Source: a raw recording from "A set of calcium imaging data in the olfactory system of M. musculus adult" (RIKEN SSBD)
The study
The authors use in vivo two-photon GCaMP imaging in adult mice to record olfactory sensory neuron (OSN) cell bodies, their axon terminals in olfactory bulb glomeruli, and mitral/tufted cells, and compare activity during nasal airflow and during odors at several dilutions.

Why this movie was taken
It is one of a series of repeated trials of one field at different airflow rates (listed files: 50, 200 and 300, probably mL/min). This is field posterior3, rate 200, trial 2. It shows OSN axon terminals in glomeruli; the GCaMP variant is not recorded. Both panels show the same 509 x 509 µm field, 1.99 µm per pixel. Left: fluorescence (gray). Right: dF/F against the 0-9 s mean; black no change, red +12%, yellow +32%, white +60% or more, blue -10%, cyan -20%. There are 104 frames, 0.429 s apart, 0.0 to 44.2 s of a 45 s recording. Airflow times are not recorded; onset at about 13 s is only inferred from sampled trials of the series, and the end is unknown. Each frame is a 3-frame running mean, without motion or bleaching correction; single sniffs cannot be resolved, and fast flicker or banding may be aliasing.

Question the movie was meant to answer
Does nasal airflow at this rate change calcium signals in OSN axon terminals, and if so in which glomeruli, when and in which direction?

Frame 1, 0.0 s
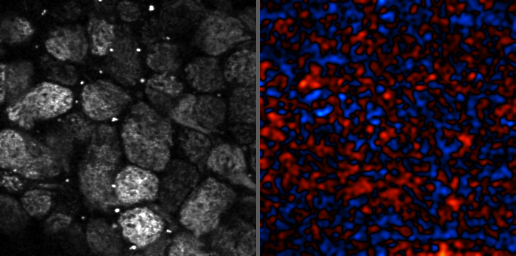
Each rounded compartment here is a glomerulus of the olfactory bulb, a ball of neuropil where axons of OSNs expressing the same odorant receptor converge and synapse onto mitral, tufted and periglomerular cells. GCaMP reports calcium in the OSN terminals only, so the dark seams are probably the unlabelled periglomerular cells, glia and vessels between glomeruli, and the tapering tails on a few glomeruli are probably axon bundles arriving from the nerve layer. When an OSN fires, calcium enters its terminals and triggers glutamate release; in other work, GABA-B and D2 receptors on these terminals reduce that entry. Many OSNs are also known to respond to air pressure, apparently through the same cAMP cascade that detects odor, so airflow alone may drive some glomeruli. It could also lower calcium in others, through less OSN firing or presynaptic inhibition, and the trial tests for both.

For now the terminals are at baseline: rises and falls are mixed in patches smaller than a glomerulus, and none fills a glomerular outline, which suggests noise and slight motion more than coordinated input. Glomeruli already differ widely in resting fluorescence, but this may reflect GCaMP expression, axon density or depth as much as resting calcium, so brightness does not rank their activity.

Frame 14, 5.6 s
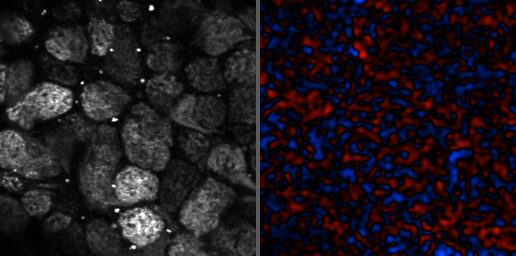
The OSN terminals stay at baseline, with no glomerulus showing a sustained calcium change as a unit. This is expected if the airflow has not yet started, and breathing alone evidently drives no large, lasting calcium entry here, although averaging hides single sniffs.

The brightest elongated glomerulus begins with a rise along one edge and a fall along the opposite one, which fades within about 2 s. Terminals sharing one receptor would be expected to change together, so this paired pattern fits slight tissue movement better than firing. The same glomerulus is faintly low at 2.6 s and faintly high at 5.6 s. That could be spontaneous or sniff-linked activity, but a shift in focus is as likely, since the swing is only a few percent, close to the background flicker. A thin dip beside a tailed glomerulus at 5.6 s follows its border, again suggesting motion.

A true airflow response would have to fill a glomerular outline and last across several frames.

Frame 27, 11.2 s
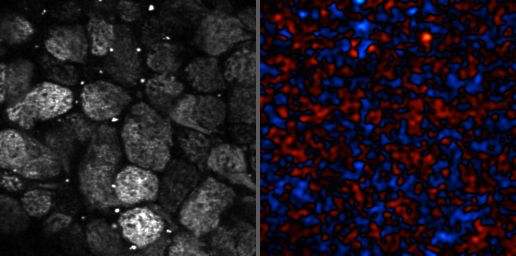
The OSN terminals remain at baseline: up to 11.2 s no glomerulus gains or loses calcium as a unit, as expected if airflow starts only at about 13 s. The faint rise in the bright elongated glomerulus fades within about 2 s, and the thin dip by the tailed glomerulus is also lost, so neither marks a lasting change in input.

Two places change more persistently, but neither looks like sensory drive. A small bright body between glomeruli rises by roughly 15-20% from 8.6 s on while the neighbouring terminals stay flat. It could be an autofluorescent granule or a labelled cell fragment, and a slight drift in focus would explain the gain. The narrow glomerulus near it shows falls and rises side by side, with the fall dominating its upper part by 11.2 s. Terminals driven by one receptor should move together, so drift again fits better than suppressed release, and later changes at these two places need caution.

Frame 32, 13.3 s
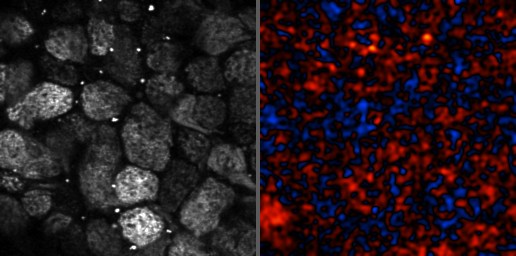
One glomerulus now appears to receive coordinated input: a dim one at the edge of the field, beside the small round glomerulus, gains calcium across most of its visible area. It was near baseline at 12.9 s and reaches roughly 10% above it at 13.3 s, the first change here to fill a glomerular outline. Terminals sharing one receptor would rise together like this if their OSNs fired and opened presynaptic calcium channels. The timing fits the inferred airflow onset. One frame of one trial could be a spontaneous burst, but the same glomerulus leads at the same moment in repeat trials of this field, so a response locked to the stimulus is more likely. Because of the running mean, the true rise may be steeper and larger.

The brightest glomeruli show no comparable gain, so resting brightness did not predict this response. A dim glomerulus near the opposite lower corner is also patchily high, but it began earlier, so its link to airflow is doubtful. The narrow glomerulus has swung from mostly low toward mixed rises, which supports drift. The weak dips cross glomerular borders and are not evidence of suppression.

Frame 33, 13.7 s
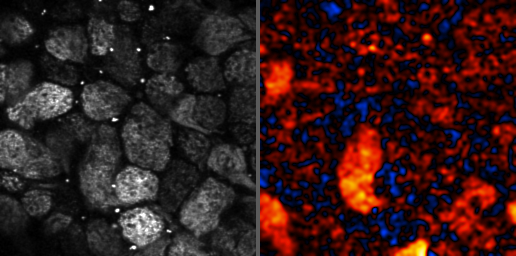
Several glomeruli now receive coordinated OSN input. The large, dim elongated glomerulus beside the two brightest round ones goes from mixed noise to a rise of roughly 15-20% across its whole outline within one frame. One at the field edge above the bright elongated glomerulus and another below the lower round one rise with it, the latter above 30%. The first responder strengthens too, to about 16%.

Rises that fill outlines without matching losses at opposite borders fit presynaptic calcium entry better than movement. The near-synchrony suggests a shared trigger, probably airflow reaching mechanically sensitive OSNs. Repeat trials of this field rise at the same moment, which a chance strong sniff would not do, although trace odor carried by the air stream could. The lead of about 0.4 s by the first responder recurs in those trials too, so its OSNs probably respond faster or at a lower threshold, even though the running mean blurs the exact delay.

The input is selective: the two brightest round glomeruli stay near baseline with small mixed dips, too patchy to call suppression. The angled, box-shaped glomerulus shows only a weak, patchy gain.

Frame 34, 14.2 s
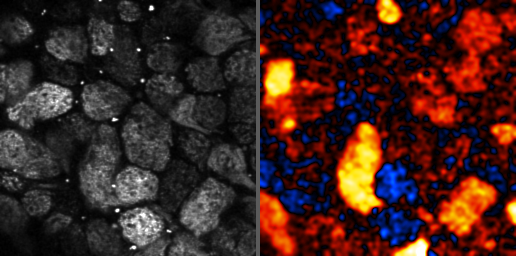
The OSN input both strengthens and spreads. The large, dim elongated glomerulus roughly reaches 30-40%, and those at the field edges above the bright elongated glomerulus and below the lower bright round one climb further, the latter near the top of the scale. The first responder gains little more, so terminals probably differ in how strongly or how long they are driven, although the running mean stretches any abrupt rise.

New glomeruli join: the small round one at the upper edge goes from near baseline to about 30%, the box-shaped one now fills its outline, and the tailed, round and large glomeruli toward the upper corner gain a weaker 10-15%. The large central glomerulus stays near baseline, so the drive remains selective.

The two brightest round glomeruli now fall, the upper by about 7% across most of its outline and the lower by about 4%, strengthening the case for real suppression. Reduced OSN firing or presynaptic inhibition could lower their calcium. In other work GABA-B inhibition of these terminals acts largely within a glomerulus (PMC7335155), so inhibition from active neighbours is the less secure version. A focus shift remains possible until the fall proves lasting.

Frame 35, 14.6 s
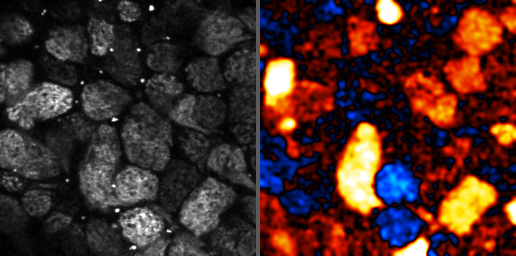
Airflow-like drive is still building in most of the OSN terminals it reached. The large, dim elongated glomerulus climbs to roughly 50%, the small round one at the upper edge and the one above the bright elongated glomerulus approach the top of the scale, and the box-shaped one passes 30%. The upper-corner group strengthens to about 20%, and the narrow glomerulus rises more evenly, to nearly 15%, so its gain is probably real. The brightest elongated glomerulus also gains about 8% across its whole outline, a weak input rather than a border shift.

The first responder instead falls back to patchy, near-baseline signal. Its rise lasted little longer than the averaging window, so it was a brief event. Movement is unlikely, because the tissue shifts by far less than a micrometre here, and a spontaneous burst is unlikely, because the rise recurs at the same moment in repeat trials. Its OSNs probably fired briefly and were then silenced or inhibited.

The two bright round glomeruli fall further, by about 13% in the upper and 7% in the lower, now more evenly within their outlines. A focus shift would have to spare the flat central glomerulus, so lower terminal calcium is more likely. Presynaptic GABA-B inhibition or reduced OSN firing could cause it; calcium alone cannot tell which.

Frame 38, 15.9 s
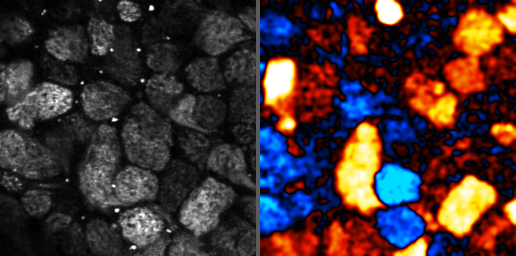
The OSN terminals now separate into driven and depressed glomeruli. Calcium in the elongated glomerulus peaked just above 50% at 15.0 s and has already sagged to about 45%, the first sign of adaptation. The box-shaped one reached about 44% at 15.0 s and holds there, and the large glomerulus toward the upper corner has levelled near 30%, so entry and clearance are probably balanced in them. A small one at the extreme upper corner is still building, to about 37%.

The falls deepen more slowly and recruit more glomeruli. The upper bright round one drops to about 20% or more below baseline, filling its outline, while the lower stays nearer 10%. The large glomerulus at the side edge falls by about 10%, and the one above the elongated glomerulus falls unevenly. The dim corner glomerulus, the first responder, passes from a rise to a fall of about 14%, suggesting brief excitation followed by suppression.

These terminals probably held tonic calcium at rest. GABA-B inhibition, reduced OSN firing, or airflow clearing ambient odor could lower it; GCaMP decay may slow the fall. Sharp glomerular borders and unequal depths argue against a uniform focus shift.

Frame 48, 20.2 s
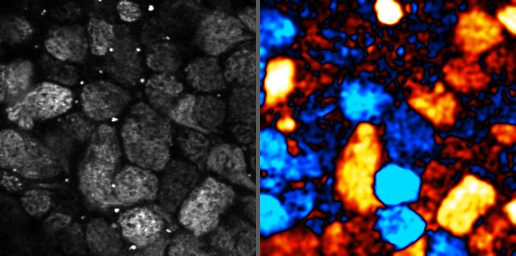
The OSN terminals shift from building a response to holding it unequally, while depression keeps deepening. Calcium in the elongated glomerulus slips from about 45% to 35%, mostly by 17.6 s, and the tailed and large upper-corner glomeruli weaken by a few percent to about a quarter. The glomerulus below the lower bright round one loses about half of its peak. The box-shaped one instead stays near 43%, so its OSNs probably still fire steadily, and the small one at the extreme upper corner keeps climbing to nearly 50%. Receptor populations therefore differ in adaptation. Falling OSN firing at the periphery or growing presynaptic inhibition could explain the decline; for prolonged odor, peripheral adaptation is favoured (PMC4585128).

The upper bright round glomerulus is beyond the scale's -20% limit, and the lower one approaches it. The fluorescence itself suggests about -30% in the upper one. The glomerulus above the elongated one, patchy at first, falls progressively to nearly 20% across its core; the side-edge and corner glomeruli also deepen. A decline over some 4 s looks too slow for indicator decay alone, favouring a lasting loss of tonic input or sustained inhibition.

The central glomerulus now dips by about 7%, and weak rises elsewhere fade. Bleaching or drift could contribute to these small losses, but not easily to the deep ones beside steady neighbours.

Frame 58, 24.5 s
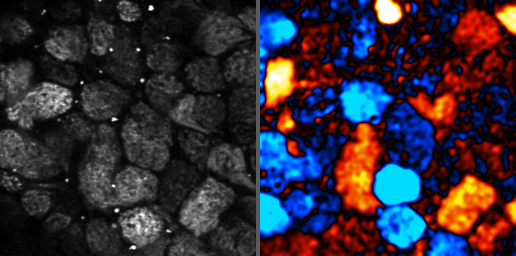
The OSN terminals hold their divided response until about 23.6 s, then the driven group loses calcium together. The elongated glomerulus stays near 34% and the box-shaped one near 43% for over 3 s, so adaptation had largely stalled, while the small extreme-corner one climbs to about 57%. By 24.5 s they read roughly 21%, 24% and 46%. The upper-corner and tailed glomeruli weaken with them, as does the strong one above the bright elongated glomerulus. Such a synchronous drop fits loss of a shared drive better than separate adaptation. Repeat trials at this rate drop at the same moment, so airflow probably ended after about 10 s; a chance pause in breathing or focus shift would not recur. The small round one stays near the scale's limit, which hides part of its fall.

The narrow glomerulus, back near baseline since about 20 s, now dips by about 9% as the drive is lost. This off-response suggests that excitation had been masking inhibition or a loss of tonic input that outlasts it.

Most depressed glomeruli show little recovery: the upper bright round one remains beyond the limit and the corner one at it, but the lower bright round one has just begun to ease, from near -20% to about -16%. Suppression therefore mostly lifts later than excitation fades. Slow presynaptic inhibition or delayed return of tonic OSN input could explain the lag.

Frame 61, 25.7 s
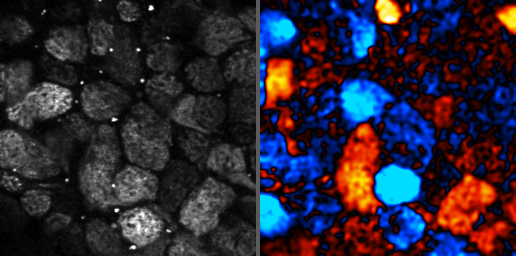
The drive to the excited OSN terminals keeps fading, and suppression now starts to lift in some glomeruli. Calcium falls in steps across the driven group: the large and round upper-corner glomeruli merge into background flicker by about 25.3 s, the tailed glomerulus drops to roughly 10%, and the box-shaped one to about 14%. The small round one at the upper edge leaves the scale's limit, revealing its own decline to about 40%. The elongated glomerulus loses less and stays near 20%, so its OSNs may still fire slightly or clear calcium more slowly.

The lower bright round glomerulus recovers from near -20% to about -7%, and the side-edge glomerulus recovers by about half. The lag after the drive dropped is therefore short for these terminals. The one above the elongated glomerulus has not recovered and remains near -20%, and the upper bright round and dim corner glomeruli remain at the limit. The narrow glomerulus deepens to about -15% across its whole outline. Suppression thus ends in some receptor populations while it begins or persists in others, which a single field-wide focus change would not produce. Opposite changes returning toward baseline strengthen the case that airflow ended, with tonic input returning or presynaptic inhibition easing.

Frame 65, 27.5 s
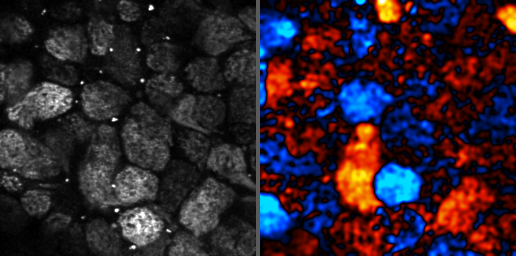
The OSN terminals keep returning toward rest, but at different rates in different glomeruli. Among the driven ones, the glomerulus above the bright elongated one falls to roughly 14%, the tailed one merges into the flicker by about 26.6 s, and the box-shaped one slips only slightly, to about 12%. The large, dim elongated glomerulus stays near 20-22% without decaying. Slow calcium clearance should produce continued decline, so this plateau favours some remaining OSN firing or partial relief from presynaptic inhibition, though drift could contribute.

Suppression is lifting gradually. The lower bright round glomerulus is back near baseline, with only a patchy dip along one side, and the one above the dim elongated glomerulus at last starts to recover, to about -13%. The upper bright round one begins to leave the scale's limit at about 26.2 s and remains near -18%. The off-dip in the narrow glomerulus halves to about -8%. Recovery over seconds looks too slow for the indicator alone, and fits tonic input rebuilding or inhibition decaying slowly. The very different speeds in neighbouring glomeruli favour a cause specific to each receptor population. The corner glomerulus stays largely at the limit, so its recovery is hard to judge.

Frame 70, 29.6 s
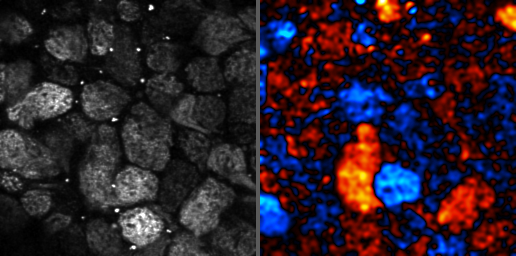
The OSN terminals are still recovering, but the depressed glomeruli now change more than most of the excited ones. The upper bright round glomerulus climbs gradually from near -18% to about -14%. The corner one leaves the scale's limit by about 28.3 s and reaches about -12%, so its recovery can now be judged. The glomerulus above the dim elongated one thins to a patchy dip of 8-9%, and the lower bright round one stays in the flicker. This smooth, seconds-long return fits tonic input rebuilding or presynaptic inhibition waning, and calcium alone cannot separate them.

Among the excited glomeruli, the one above the bright elongated one fades to about 6% and the small round one at the upper edge to about 22-26%. The dim elongated glomerulus holds near 20% and the box-shaped one near 10%, each only slightly lower than at 27.5 s and still filling its outline. Such near-plateaus weaken slow calcium clearance as the explanation and favour residual firing or a raised presynaptic baseline, perhaps from relieved inhibition, although focus drift remains possible.

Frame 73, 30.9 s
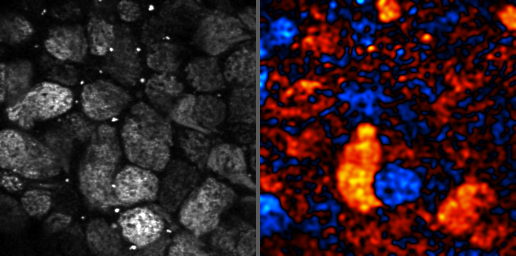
The OSN terminals show no clear second response: the two excited glomeruli that had plateaued edge up by only 3-4%. The large, dim elongated glomerulus goes from about 19% to 22% and the box-shaped one from 10% to 14%. Glomeruli that carry no excitation lift by a similar amount at the same time, including the central, lower bright round and brightest elongated ones. A shared focus or brightness shift can therefore account for most of it, although slightly stronger OSN firing or easing presynaptic inhibition cannot be excluded. The small round one at the upper edge does not join, but keeps fading to about 19%.

Suppression continues to lift. The upper bright round glomerulus reaches about -8%, a gain of roughly 6%, which is only a little more than the field-wide lift. The one above the dim elongated glomerulus keeps a patchy dip of about 6%, and the corner glomerulus remains near -9%. Because the same lift adds to these values, part of this recovery may be apparent. The steady course since 27 s still favours a real return of tonic input or a waning of inhibition.

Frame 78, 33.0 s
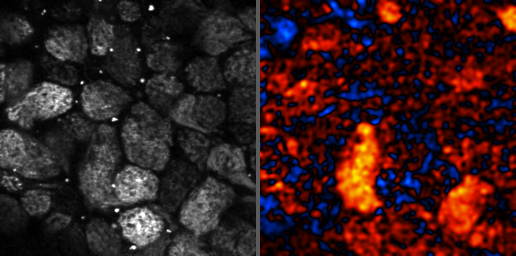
Suppression is nearly over in the most strongly depressed OSN terminals, while the excited ones stay above rest. The upper bright round glomerulus loses its even dip of about 8% and by 33.0 s keeps only scattered lows, mostly on one side. The corner glomerulus thins to a patchy dip of about 3%, and the one above the dim elongated glomerulus merges into the flicker. A dim glomerulus in the opposite upper corner keeps a patchy dip of about 6%, so recovery is not uniform.

The return took roughly 8-9 s after the drive dropped in the upper bright round glomerulus, but only about 3 s in the lower one. One bulb-wide inhibitory signal decaying at a single rate would not give such unequal times. Tonic OSN input rebuilding at its own pace in each receptor population, or inhibition confined to each glomerulus, fits better.

The elongated glomerulus holds near 20-22% and the box-shaped one near 14-15%. They have not decayed since 30.9 s but neither have they grown, while the small round one at the upper edge slips slightly. This suggests a raised baseline or drift more than a second airflow response.

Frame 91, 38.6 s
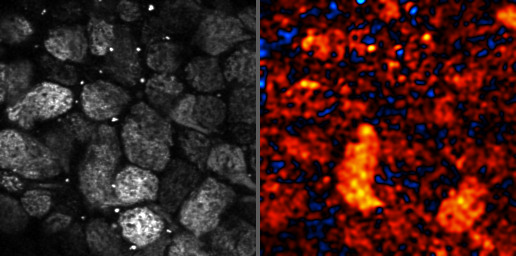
Most OSN terminals have now settled, apart from a raised level in the excited glomeruli. The large, dim elongated glomerulus stays near 20% and the box-shaped one near 16%, with no clear decay or new rise, while the small round one at the upper edge fades to a patchy 10%. The upper bright round glomerulus dips patchily again at 34.8 s, by about 3%, but is near baseline by about 36.9 s. The dim upper-corner glomerulus also recovers, keeping a low only along its border, so suppression is essentially over.

The round glomerulus beside that corner rises from about 7% to 14% across its outline by 36.0 s, which could be late OSN firing; repeat trials show at most a rise of a few percent there. From 36.9 s its signal breaks into grains, and nearby bright bodies show paired gains and losses, indicating tissue movement. Weak gains of about 4% also spread across undriven glomeruli, so movement or focus drift may contribute to this late rise, the final recovery and part of the persistent plateaus. A gain that small cannot account for all of the excess in the elongated glomerulus.

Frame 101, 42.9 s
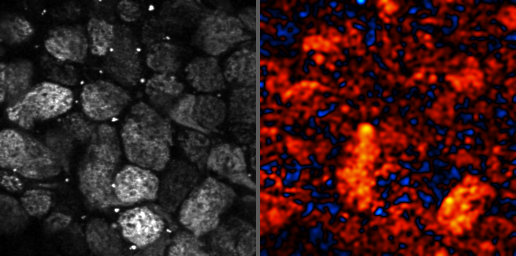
The OSN terminals end the trial near rest, with a small raised level left in the excited glomeruli. The large, dim elongated glomerulus holds near 20% until about 40.8 s, then slips to about 16% and becomes patchier in its lower half, while the box-shaped one reads about 15%, down by 1-2%. These changes are no larger than the frame-to-frame swings seen since 30 s, so they do not show that the two receptor populations now behave differently; fluctuating OSN firing or local movement would look the same.

The upper bright round glomerulus shows only mixed flicker, so its suppression has not returned. The brightest elongated glomerulus pairs a rise along one border with a thin dip along the opposite one, strongest around 40-41 s, which again indicates movement. The late riser near the upper corner remains at about 11%, smoother than at 38.6 s, so a small calcium gain there is still possible.

Overall, the terminals showed selective, opposite, largely reversible responses consistent with airflow. One trial alone could not tie them to the stimulus, but the same onset, fall and recovery in repeat trials at this rate make a stimulus-locked cause very likely.

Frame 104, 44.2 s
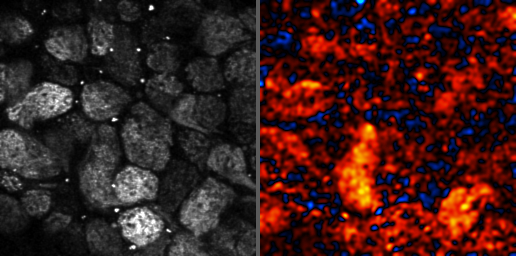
The OSN terminals finish the trial without a new coordinated response, and the raised calcium in the excited glomeruli has still not decayed. The large, dim elongated glomerulus regains its recent slip, returning from about 16% to 18-20% by 43.8-44.2 s as its lower half fills in again, while the box-shaped one stays near 15% but grows patchier. Both therefore fluctuate around a lasting offset.

The late riser near the upper corner fades to a patchy 8%, only slightly above the field-wide gain of about 4%, so it was at most a weak, transient input. The brightest elongated glomerulus keeps its border gain beside an opposite dip, again indicating displacement.

Both bright round glomeruli stay out of suppression. Roughly 20 s after the drive fell, the leftover gain is too long-lived for indicator decay. Drift explains a few percent of it, since undriven glomeruli also sit slightly high. Residual firing or relieved presynaptic inhibition could supply the rest. The same two glomeruli also stay raised in repeat trials at this rate, but by different amounts, from almost nothing to more than 10%, so the after-effect is real but variable.

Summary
OSNs that share an odorant receptor converge on one glomerulus, so GCaMP in their terminals reports the presynaptic calcium that controls glutamate release there. Until about 13 s, no glomerulus showed a lasting calcium change as a unit. From 13.3-13.7 s, several filled their outlines with rising calcium. At 15.0 s the large, dim elongated glomerulus peaked just above 50% and then sagged to about 34%, while the box-shaped one held near 44%. The small round one at the upper edge passed the scale's limit, and a small one at the extreme upper corner kept climbing until 23.6 s. From 14.2 s the two bright round glomeruli fell, and others followed; the upper passed -20% by about 16 s and probably reached about -30%. The dim corner glomerulus went from a brief rise to a deep fall.

At about 23.6-24.5 s the driven terminals lost calcium together, suggesting that a shared drive of about 10 s had ended. The narrow glomerulus then dipped to about -15%. Suppression lifted within about 3 s in the lower bright round glomerulus and over 8-9 s in the upper, probably through returning tonic input or waning presynaptic inhibition. The elongated and box-shaped glomeruli still held about 20% and 15% at 44.2 s, of which about 4% is field-wide drift.

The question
Yes, very probably. Terminal calcium changed in selected glomeruli and in both directions. It rose in the elongated, box-shaped, small round and several edge glomeruli, and fell in the two bright round, corner, side-edge and dim upper-corner ones and in the one above the dim elongated glomerulus. The brightest elongated glomerulus showed a brief rise of about 8% at onset and otherwise mainly movement. The frames from 13.3 to 15.9 s show onset, 20.2 s the divided state, 24.5-25.7 s the loss of drive and 33.0 s near-complete recovery from suppression. Sharp glomerular borders, opposite neighbours and sub-micrometre displacement argue against movement or focus drift as the main cause. Three repeat trials at this rate reproduce the same glomeruli, signs and times, which makes spontaneous activity or a chance change in breathing unlikely. One trial at rate 50 drives most excited glomeruli less, and one at 300 drives several of them harder or longer. Airflow is therefore the probable trigger. Its timing is still unrecorded, and trace odor in the air stream or breathing changes evoked by the stimulus remain possible.

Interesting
1. Driven and depressed glomeruli touch: the elongated one holds raised calcium while the upper bright round one beside it falls (24.5 s). The opposition is secure, but inhibition from that neighbour is doubtful. At rate 50 the elongated glomerulus returns to baseline within about 4 s while the round one stays beyond -20%, and other work finds GABA-B inhibition of these terminals largely within a glomerulus (PMC7335155). Lower OSN firing is at least as likely. Image OSN cell bodies, and repeat with a GABA-B blocker on the bulb.

2. The corner glomerulus rises at 13.3-14.2 s, then falls beyond the scale's limit. Both phases recur in repeat trials, so movement or a chance burst is unlikely. At rate 50 the same glomerulus rises and stays raised, with no fall. Weak flow may thus excite it, while stronger flow adds suppression. More flow rates, faster imaging and recorded airflow would test it.

3. Depressed terminals recover, yet the elongated and box-shaped glomeruli stay raised about 20 s after the drive drops. Repeat trials at this rate also show it, with variable size, but not the rate 50 trial. That could reflect residual firing or relieved presynaptic inhibition. Confidence is moderate, because drift contributes. Test with longer recordings, no-flow controls, a calcium-insensitive marker and logged breathing.

